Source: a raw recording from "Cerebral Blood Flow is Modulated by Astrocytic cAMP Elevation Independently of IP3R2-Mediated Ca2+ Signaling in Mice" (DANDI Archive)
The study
Astrocytes wrap the brain's blood vessels. The authors ask whether raising astrocyte cAMP changes vessel diameter, and whether this needs calcium release through the IP3 receptor type 2. In test mice, astrocytes carry bPAC, an enzyme that makes cAMP under blue light.

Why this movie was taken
It is one of many recordings, from the control group compared with bPAC mice. Awake female C57BL/6j mouse, about 10 weeks old; somatosensory cortex from above, one-photon macroscope. A red astrocyte calcium indicator (560 nm excitation) brightens as calcium rises; vessels are dark and single cells are not resolved. Left: fluorescence. Right: smoothed change from the first 14 s (mid-grey none, white brighter, black dimmer; -20% to +20%). Blue light is on from 14.2 to 15.2 s; an even flash then is light leaking into the camera. The clip runs 0 to 89.4 s in 150 frames, about 0.6 s apart, each averaging 3 raw frames; it is an excerpt of a longer recording. Motion and bleaching are not corrected; blood volume, movement and bleaching also change brightness. Scale not recorded; orientation may be rotated or mirrored. The recording was not chosen for what it shows and may be uneventful.

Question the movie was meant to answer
In a mouse of the control group, does fluorescence over the cortex or vessels change around a 1 s blue-light pulse, and if so where and when?

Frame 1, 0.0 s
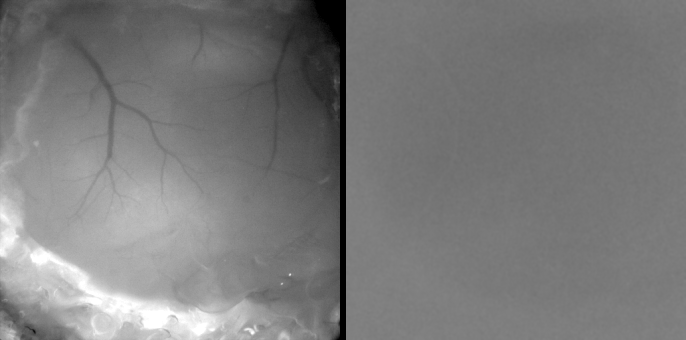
Astrocytes tile this somatosensory cortex, and their endfeet wrap the vessels that branch through and over it. Each pixel pools the calcium indicator from many astrocytes, so only signals shared by a population can show. The vessels appear as dark trees because blood lacks indicator and haemoglobin absorbs light; two large pial trunks taper into fine branches, though this frame alone cannot separate arteries from veins. In other work, astrocyte calcium rises over seconds, often after noradrenaline release during arousal or locomotion, largely through IP3 receptor type 2. Arteriole muscle sets vessel diameter, and astrocytes may modulate it.

In bPAC mice, blue light would make astrocytes produce cAMP. This control animal tests what the light does without that response: any change after the pulse would have to come from light itself, heating, arousal, or spontaneous activity.

Fourteen seconds before the pulse, the cortex looks quiet. The change map is nearly uniform and only slightly below the baseline average, with no bright patch of raised astrocyte calcium and no clear vessel outline to suggest dilation or constriction. The small, diffuse deficit probably reflects ordinary drift in calcium, blood volume or illumination. The uneven raw brightness probably reflects expression, tissue optics and lighting, so it cannot be read as calcium level.

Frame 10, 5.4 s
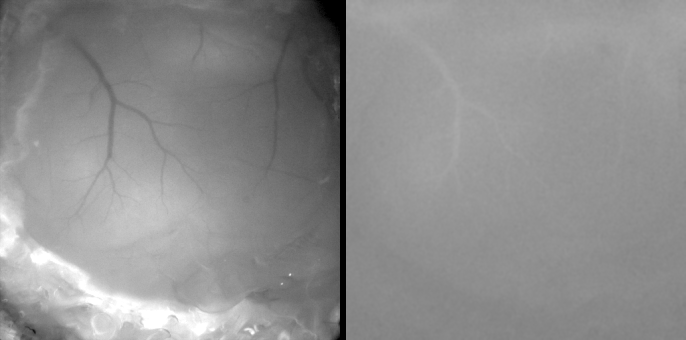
The mouse probably moves or becomes aroused here, and the astrocyte network begins a spontaneous, shared calcium rise almost nine seconds before the blue light, so the pulse cannot be its cause. The cortex stays quiet to about 3.0 s. At 4.2 s the tissue slips sideways by roughly a twentieth of the trunk's width, and the window margin where the large trunk enters brightens about a second before central cortex. Both vessel trees stand out brightest at 4.8 s, and the tissue between them reaches about 4% above baseline by 5.4 s.

Movement does not explain the bright trees, because they are clearest after the tissue has slipped back. Less blood is one reading: in other work, locomotion quickly lowers haemoglobin in large draining and meningeal veins (PMC11931294). Endfeet leading the wider astrocyte population would fit too, perhaps after noradrenaline release. Apparent vessel calibre stays steady within about 2%, so narrowing remains inferred.

The slight initial deficit may simply reflect a baseline average that includes this later rise, rather than drift.

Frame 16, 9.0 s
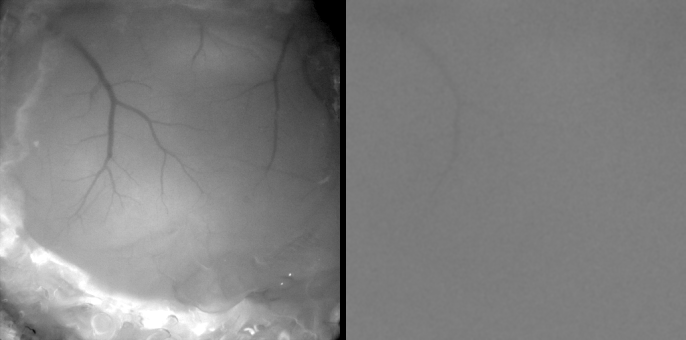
The astrocyte population probably completes a brief, spontaneous calcium rise here, still five seconds before the blue light. Tissue brightness peaks at 6.0-6.6 s, roughly 6% above baseline and 7-8% around the largest vessel tree, then returns to about baseline by 9.0 s. Such a quick decline is fast for a population astrocyte signal, so rising blood absorption may contribute. The tissue has not shifted measurably since 5.4 s, so sideways movement does not explain it.

The largest vessel tree reverses: its bright trace fades at 6.0 s, turns dark from about 6.6 s, stands out clearly at 7.8-8.4 s and weakens by 9.0 s. The second tree does the same at about half the size, as expected from its weaker contrast, so the change is not special to one tree and cannot tell artery from vein. A gain in blood, perhaps arousal-linked, would fit. Apparent calibre does not measurably change.

Bright while tissue brightens and dark while it dims is also what a signal along the vessels would give if it ran slightly ahead of the tissue, so an endfoot contribution remains possible.

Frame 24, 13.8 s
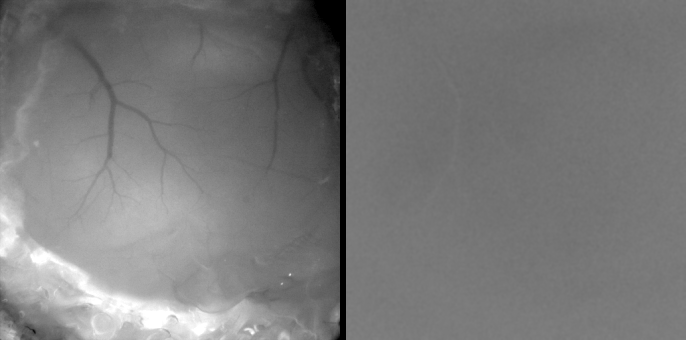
The two vessel trees and the cortex between them keep fluctuating together, which probably reflects small spontaneous changes in vascular tone or blood volume. The largest tree's dark trace fades by 10.2 s, turns bright along trunk and branches at 10.8-11.4 s as tissue recovers from nearly 2% below baseline to about the average, and turns dark again at 12.0-12.6 s as tissue falls back. The second tree follows each swing more weakly. By 13.8 s only a thin bright line remains along the main trunk.

Less blood would brighten vessels and tissue together, and more would dim both, so these swings need no astrocyte calcium. Slow vasomotion in awake mice is a candidate, but a few weak swings cannot establish a rhythm, and apparent calibre shows no change.

The tissue lies about 2% below baseline by 13.2-13.8 s, without a discrete patch. Because the baseline average includes the earlier peak, a small deficit is expected.

This is the state just before the pulse: any later vessel trace or tissue change must exceed these spontaneous swings to be credited to blue light.

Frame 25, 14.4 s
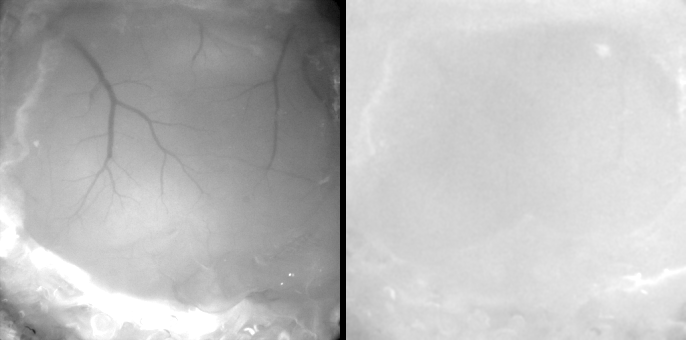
Blue light now reaches the cortex, but the astrocytes have not shown a calcium response. The signal jumps from about 2% below baseline to roughly 12-15% above it within one 0.6 s step. It rises over cortex, vessels and the tissue outside the window together, and most strongly at that non-cortical margin. Astrocyte calcium could not produce that pattern, whereas light leaking into the camera would.

The leak hides any small calcium or blood-volume change underneath. The large trunk's faint bright trace is lost, but that cannot be read as a change in tone, and raw vessel calibre looks the same.

Without bPAC, these astrocytes should make no light-driven cAMP. The pulse could still slightly warm the tissue or arouse the mouse if it sees the light, and in other work blue light can directly brighten some red calcium indicators. Only a signal that outlasts the pulse and exceeds the earlier spontaneous swings would point to such effects.

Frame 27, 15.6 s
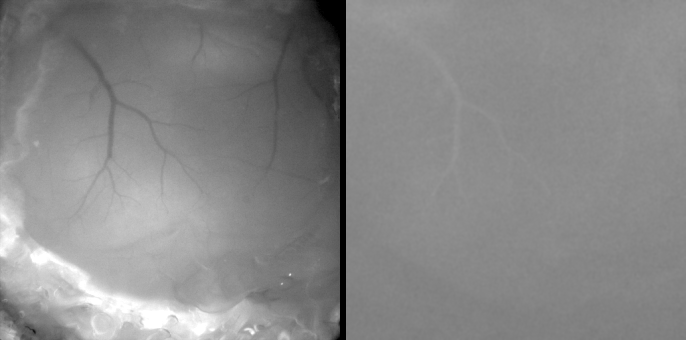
The blue light has ended, and a small shared rise may already be under way. The flash falls to about 10% above baseline at 15.0 s, then its bright pattern at the non-cortical margin disappears by 15.6 s. That abrupt, shared loss confirms light leak, since a population calcium signal would decay more slowly.

At 15.0 s the tissue also slips sideways by about a twentieth of the trunk's width, in the same direction as at 4.2 s, and it is back by 15.6 s. The mouse probably moved, perhaps in reaction to the visible flash, though no behaviour is shown.

The cortex is left about 2% above baseline, four points higher than just before the pulse, while tissue beyond the lower window margin gained only about one. Leak alone would not favour cortex this way; an early calcium rise, less blood absorption or direct blue-light brightening of the indicator could.

Both vessel trees are now brighter than the tissue along trunk and branches. This is much stronger than the thin line at 13.8 s, so it probably began during or after the pulse. It would fit reduced blood content, as at the onset near 4.8 s, although apparent calibre does not measurably change.

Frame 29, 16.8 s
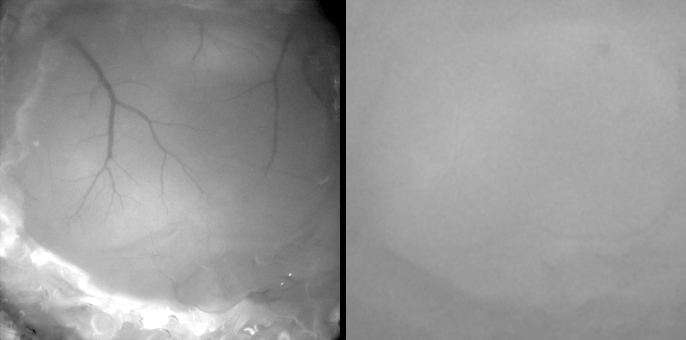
The astrocyte population probably now mounts a shared calcium rise, which had begun by 15.6 s, within about half a second of the blue light ending. The cortex climbs from about 2% above baseline at 15.6 s to 5% at 16.2 s and 7% at 16.8 s, while tissue beyond the lower window margin reaches only about 2%. A signal that grows after the pulse and favours cortex cannot be the light leak.

Both vessel trees stay brighter than tissue at 16.2 s, then almost merge into it by 16.8 s. Blood absorption there may be returning toward the tissue level, perhaps as the vessels begin to relax. The tissue is back in its earlier position, so a sideways shift does not explain the change, and apparent calibre is unchanged.

This sequence and size resemble the spontaneous event near 6 s, including a brief sideways slip before the rise. In other work, startle raises cortical astrocyte calcium through noradrenaline (PMC6981284), so arousal by the flash is a plausible cause. Direct indicator brightening fits less well, because it should be greatest as the light ends rather than grow afterward. Coincidence remains possible.

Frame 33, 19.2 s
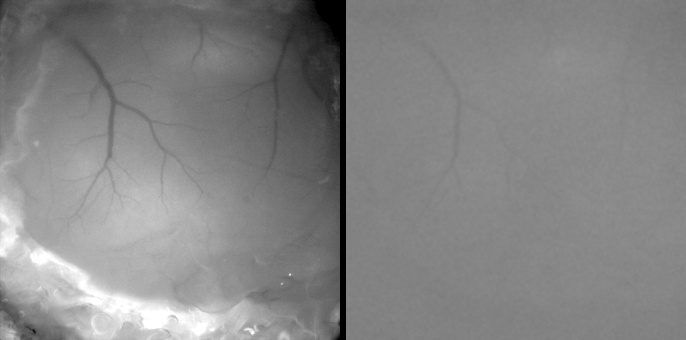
The astrocyte population probably finishes its shared calcium rise while the vessel trees relax or gain blood. Tissue brightness holds a peak at 16.8-17.4 s, at roughly 6-8% above baseline and strongest beside the largest trunk, then eases at 18.0 s and drops to about 1% by 19.2 s. This decline is again quick for astrocyte calcium, so rising blood absorption across the tissue may steepen it.

The largest trunk turns faintly dark at 17.4 s, its branches join by 18.6 s, and the trace is clearest at 19.2 s, as the tissue signal fades. The second tree darkens too, in rough proportion to its weaker contrast. The tissue has not shifted sideways, favouring blood absorption over movement, though apparent calibre is unchanged.

Size, duration and bright-to-dark vessel order repeat the spontaneous event near 6 s, so nothing distinctive to blue light follows the pulse. Strong blue light can relax arteriole muscle directly in mice without light-sensitive proteins (PMC5290324), but a similar darkening occurred without light. Arousal by the flash or chance timing explains the whole sequence more simply.

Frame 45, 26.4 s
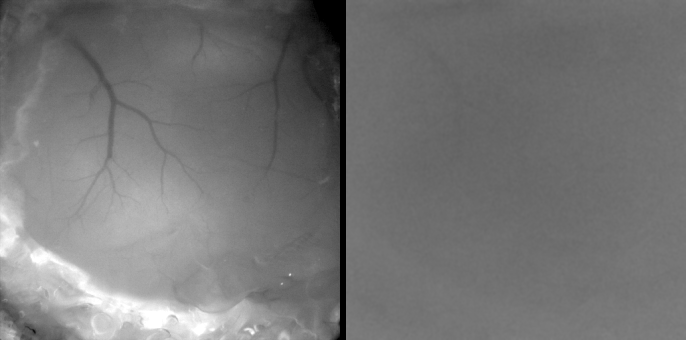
The astrocyte population settles back to a quiet state, with no delayed calcium rise up to 11 s after the blue light. Tissue brightness slips from about 1% above baseline at 19.2 s to 1% below by 20.4 s, stays near 2% below from 21.6 to 25.2 s, then dips to roughly 3% below at 26.4 s. Most of this simply restores the level just before the pulse. The last dip is slightly deeper across central cortex than toward the lower window margin, so a little extra blood volume or lower resting calcium could add to any bleaching, but it is too small to call an event.

The largest vessel tree loses its dark trace by 20.4 s, so its probable dilation or blood gain was as short-lived as the one before the pulse. A thin bright line along the trunk at 21.6-24.0 s, partly edged by dark at 22.8 s, fits slight movement better than constriction. By 26.4 s only a faint dark trace remains along the upper trunk, and raw calibre looks unchanged.

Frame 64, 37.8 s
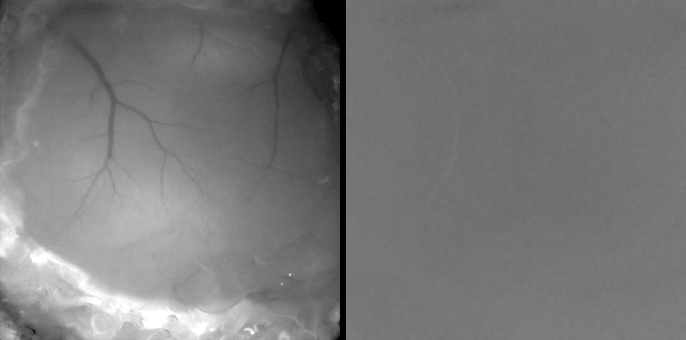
The astrocyte population stays quiet from 12 to 23 s after the blue light, with no delayed shared calcium rise. The tissue lies about 3% below baseline at 26.4-28.2 s, recovers to about 2% below by 32.4-34.2 s, dips faintly at 36.0 s and returns by 37.8 s. Because the deficit partly recovers, bleaching alone cannot explain the dip at 26.4 s. Small swings in blood volume or resting calcium are probably involved, but they remain far below the two earlier peaks.

The largest vessel's trunk shows a thin bright line at 28.2 s that fades by 32.4 s, a faint dark trace at 36.0 s and a bright line again at 37.8 s. This could be weak spontaneous vasomotion. However, the line favours the trunk and its lower continuation over the side branch, so slight sideways movement could also produce it. Raw calibre looks unchanged, and nothing suggests lasting dilation or constriction after the pulse.

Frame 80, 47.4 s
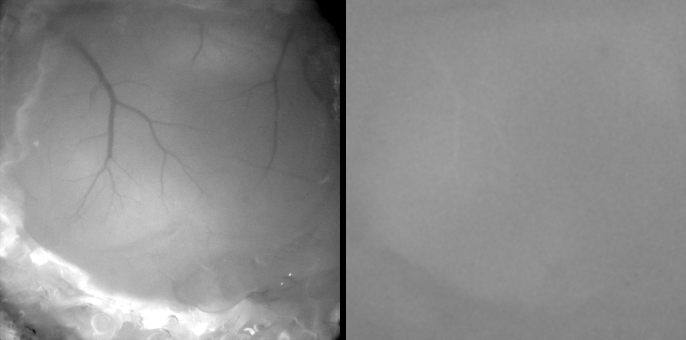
The astrocyte population probably begins another spontaneous, shared calcium rise, about 32 s after the blue light ended. The cortex stays quiet at 1-2% below baseline through 45.6 s, then crosses baseline at 46.8 s and reaches roughly 3% above by 47.4 s. The rise is strongest around the largest vessel tree, while tissue beyond the lower window margin brightens much less, so a uniform change in illumination fits poorly.

The largest vessel's trunk is faintly dark at 44.4 s and slightly bright at 45.6 s. By 47.4 s, its trunk and side branch are both faintly brighter than the brightening tissue, and the second tree is too. That resembles 5.4 s more weakly and would fit reduced blood absorption, although endfoot calcium could contribute. The tissue slips only very slightly, far less than at 4.2 s, and apparent calibre is unchanged.

A similar onset this long after the pulse strengthens the case that these astrocytes produce such events without blue light. The rise at 16-17 s may therefore have coincided with the pulse by chance, though arousal by the flash remains possible.

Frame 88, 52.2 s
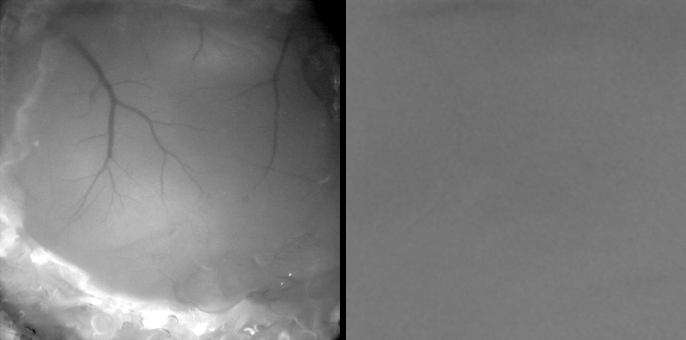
The astrocyte population probably completes its third brief calcium rise, while both vessel trees gain blood or relax. Cortical brightness climbs to about 6% above baseline at 48.0 s and peaks near 7% at 48.6 s, reaching about 9% beside the largest trunk. It then falls to 6% at 49.2 s, 3% at 50.4 s and 2% below baseline by 52.2 s, again quick for astrocyte calcium alone.

The largest tree's faint bright trace merges into the tissue at 48.0-48.6 s and turns abruptly dark along trunk and branches at 49.2 s, one step after the tissue peak. It weakens along the branches by 50.4 s, lingers on the trunk at 51.6 s and nearly vanishes at 52.2 s. Weaker indicator signal over the vessel cannot alone explain it, because the trace is absent at 48.0 s in bright tissue and persists once tissue falls below baseline. Greater blood content fits better, though apparent calibre does not measurably change. The second tree darkens in step at about half the size, as in the earlier events.

This sequence closely matches the post-pulse event, so blue light is not required to produce it.

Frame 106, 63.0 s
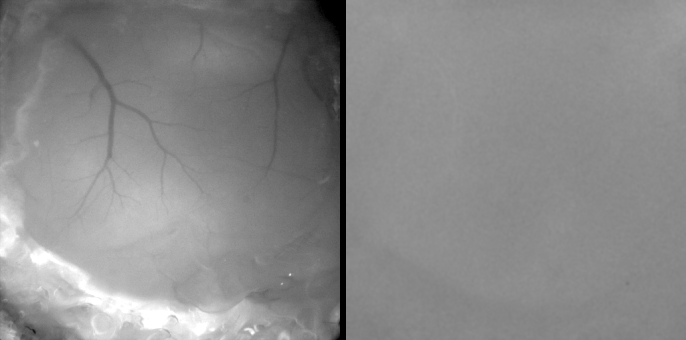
The vessel trees and cortex go through a brief swing before the astrocyte population probably begins a fourth shared calcium rise, almost 48 s after the blue light ended. The cortex sinks to nearly 4% below baseline at 55.8 s, jumps to about 1% above at 58.8 s, drops back to 2% below at 60.0 s, and climbs again to roughly 2% above by 61.8-63.0 s. Recovery from the trough rules out bleaching as its main cause.

The largest tree swings with it: thinly bright along its trunk at 55.8 s, bright in trunk and branches at 58.2 s, clearly dark at 60.0 s, bright again at 61.2 s, then nearly merged into the tissue by 62.4-63.0 s. The second tree brightens as well at 58.2 and 61.2 s. Such quick reversals, with vessels and tissue brightening and dimming together, fit changing blood content better than calcium, which would hardly rise and clear in about two seconds across a population. The tissue shifts only slightly, and apparent calibre is unchanged.

The rise at 63.0 s is therefore only tentatively calcium; part of it may be blood leaving the tissue.

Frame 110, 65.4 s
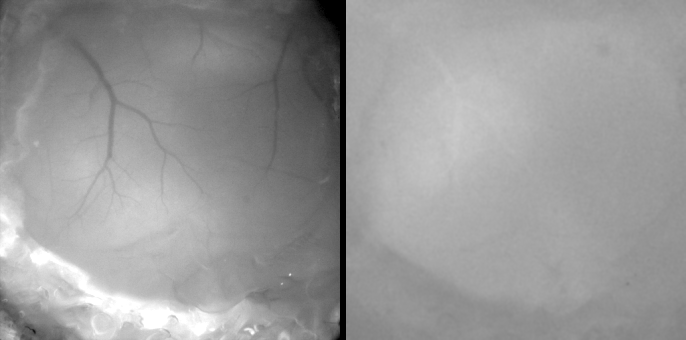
The astrocyte population's fourth calcium rise probably now accelerates, about 50 s after the blue light ended. The window margin where the largest trunk enters brightens first, to about 6% above baseline at 63.6 s. Cortical brightness then climbs from about 2% at 63.0 s to roughly 7% by 65.4 s. It reaches about 10% around the largest vessel tree, where a broad patch emerges at 64.2 s and strengthens through 64.8 s. Tissue beyond the lower window margin brightens less, so a uniform illumination change fits poorly. Locally this slightly exceeds the post-pulse rise, further weakening any special role for blue light.

The largest tree probably holds less blood, or absorbs less light, as calcium rises: its trunk becomes faintly brighter than the bright tissue from 63.6 s, and the side branch joins by 65.4 s, while the second tree brightens weakly. The patch lies around the vessel, so endfoot and nearby astrocyte calcium could add to the trace. The tissue shows no measurable sideways shift, and apparent calibre is unchanged. No dark trace has appeared yet.

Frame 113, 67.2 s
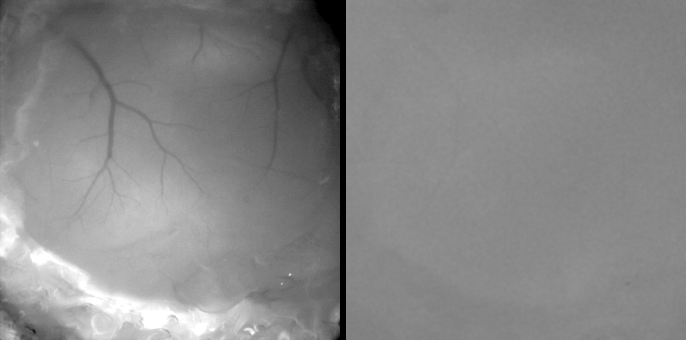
The astrocyte population's fourth calcium rise probably ends here, and the largest vessel tree returns to the tissue level without a clear gain in blood. The patch around that tree eases from about 10% above baseline at 65.4 s to 9% at 66.0 s, then drops to 5-6% at 66.6 s and about 2% by 67.2 s, leaving nearly even cortex.

The trunk and side branch lose their visible bright trace by 66.0 s, while tissue is still near its peak. Only a very thin dark line is visible along the trunk at 66.6-67.2 s, several times weaker than the dark traces of the first three events, and the second tree shows almost nothing. This event therefore lacks the clear dark phase, so a bright tissue peak need not be followed by a strong gain of blood in the surface vessels. Apparent calibre is unchanged.

Losing most of the signal in about 1.8 s is very fast for calcium clearance across an astrocyte population. Haemoglobin absorption within the tissue may contribute, and brightness outside the window also falls somewhat, so illumination may too. The rise's amplitude is therefore not a clean calcium measure.

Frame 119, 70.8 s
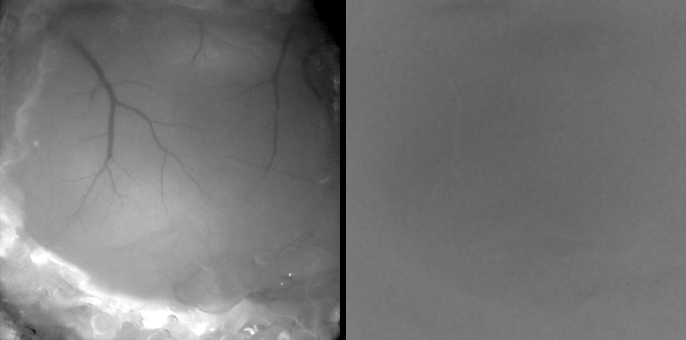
The astrocyte population settles into a post-event trough, while the largest vessel tree briefly narrows or loses some blood. The cortex slides from about 2% above baseline at 67.2 s to about 2% below by 68.4 s, then to roughly 4% below by 70.8 s, less toward the lower window margin. This matches the trough at 55.8 s, which later recovered, so calcium falling to its resting level plus extra blood in the tissue explains it better than bleaching.

The trunk, side branch and lower branches turn faintly brighter than tissue at 69.0 s, peak at 69.6 s and mostly fade by 70.8 s. The tissue's slide pauses and reverses slightly at 69.6 s, then resumes as the trace fades, and the second tree brightens a little too. Vessels and tissue again move together, as at 10.8 s. That trace also came four to five seconds after a calcium peak, so a rebound in vascular tone is possible, but no such trace stood out four seconds after the second and third peaks. Ongoing vasomotion explains it as well. The tissue shows almost no sideways shift, and apparent calibre is unchanged.

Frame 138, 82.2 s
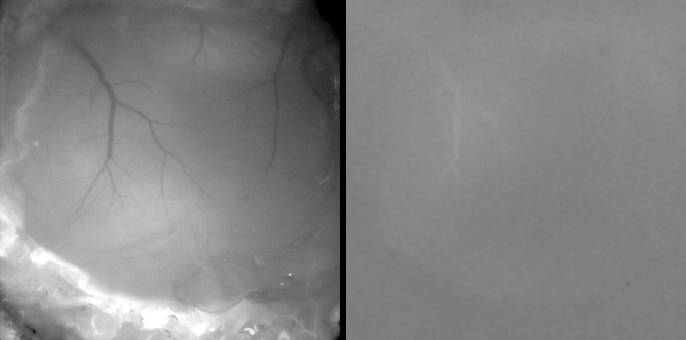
The vessel trees and cortex swing together before the astrocyte population probably begins a fifth shared calcium rise, about 65-67 s after the blue light ended. The cortex sinks to about 5% below baseline at 74.4 s, recovers to 1-2% below at 78.0 s, falls again to more than 4% below at 79.2 s, then climbs to 1% above by 82.2 s, most around the largest vessel tree and less beyond the lower window margin. The window margin where that tree enters brightens first, at 80.4-81.0 s. Repeated recovery argues against bleaching alone.

The largest tree turns faintly bright at 72.0 and 75.0 s and clearly so at 76.8-77.4 s, as tissue recovers. A thin dark trace replaces it at 78.6 s, as tissue falls, and it is bright again at 80.4-82.2 s, as tissue rises. The second tree follows. Because the 77 s swing raises tissue by three to four points and is lost within about a second, changing blood content explains it better than calcium. Ongoing vasomotion probably supplies such swings, with the larger rise added at the end. Apparent calibre is unchanged, so narrowing remains inferred.

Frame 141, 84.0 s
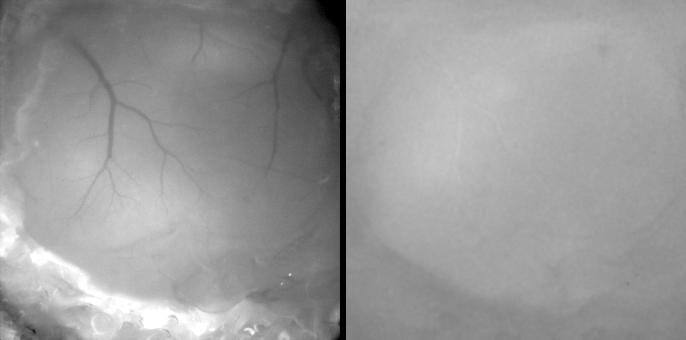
The astrocyte population's fifth calcium rise probably spreads and strengthens here, about 69 s after the blue light ended. Cortical brightness climbs from about 1% above baseline at 82.2 s to 4% at 83.4 s and 7% at 84.0 s. By then it approaches 10% in broad patches flanking the largest vessel tree. Tissue beyond the lower window margin gains only about 2%, so illumination cannot explain the whole pattern. The repeated preference for this territory could reflect locally stronger astrocyte activity, indicator expression or vascular change.

The tissue slips sideways at 82.8-83.4 s by about a twentieth of the trunk's width, in the same direction as at 4.2 and 15.0 s, and is halfway back by 84.0 s. The mouse probably moves as the rise builds, which would fit arousal or motor activity driving it, though no behaviour is shown.

The largest tree was already bright before this slip and probably still holds less blood as calcium rises. Its trace extends into finer branches by 83.4 s, then fades from the upper trunk by 84.0 s, leaving thin bright lines along the lower trunk and side branch that the slip could sharpen. No dark trace yet suggests dilation, and apparent calibre is unchanged.

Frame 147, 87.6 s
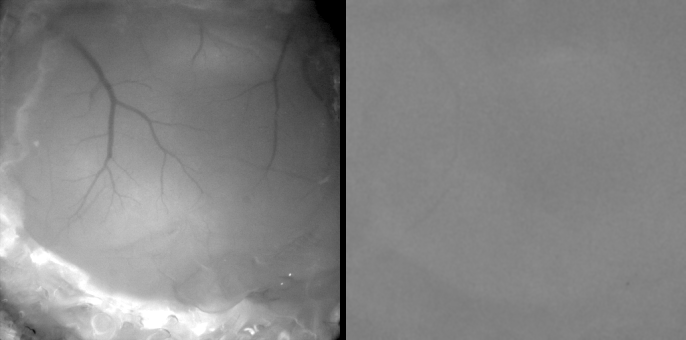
The astrocyte population probably reaches its strongest shared calcium rise of the clip here, 70 s after the blue light ended. Cortical brightness grows to about 10% above baseline at 85.2 s, and to 14-15% in a patch beside the largest trunk. It eases little by 85.8 s, then falls to 6-7% at 86.4 s and about 1% by 87.6 s. This exceeds the post-pulse rise, so the post-pulse event was not unusually large. Brightness outside the window also falls, so movement or illumination may steepen the decline along with haemoglobin absorption.

The largest vessel tree probably switches from narrowing to dilation or blood gain near the tissue peak. Its thin bright trace almost merges at 84.6 s, the trunk is dark by 85.2 s, and the branches and other trunk join at 85.8 s. Bright tissue alone cannot explain this, since the trace was absent in already bright tissue at 84.6 s, but its fading by 87.6 s partly reflects lost tissue signal. Raw calibre looks unchanged.

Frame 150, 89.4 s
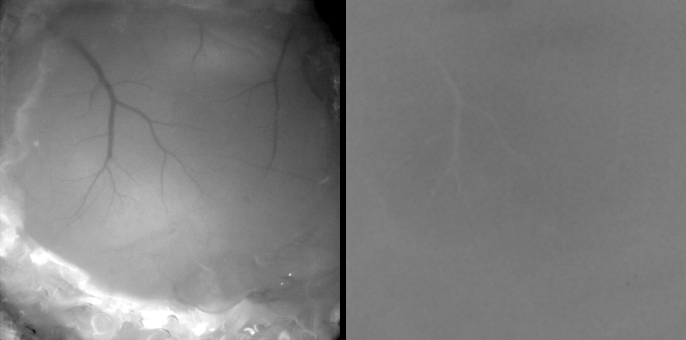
The astrocyte population falls back into a post-event trough, while the vessel trees swing from holding more blood to holding less. The cortex drops from about 1% above baseline at 87.6 s to 1-2% below by 88.2 s, then levels off near 2% below. A faint dark trace remains on the upper trunk at 88.2 s; the lower trunk turns faintly bright at 88.8 s, and trunk, side branch and lower branches are clearly bright by 89.4 s. The second tree brightens more weakly, and the tissue shows no measurable sideways shift, so blood content fits better than movement, though apparent calibre is unchanged.

The bright phase comes as the tissue's fall stops, as at 69.6 s. Across the clip the trees are usually bright while tissue brightens and dark while it dims, so this trace need not be a special rebound after a calcium peak.

Only the light leak is clearly produced by the pulse. A brief sideways slip and a shared rise followed it closely, but similar slips came with the rises near 6 and 85 s without light. Arousal by the flash is plausible, and this single trial cannot exclude chance.

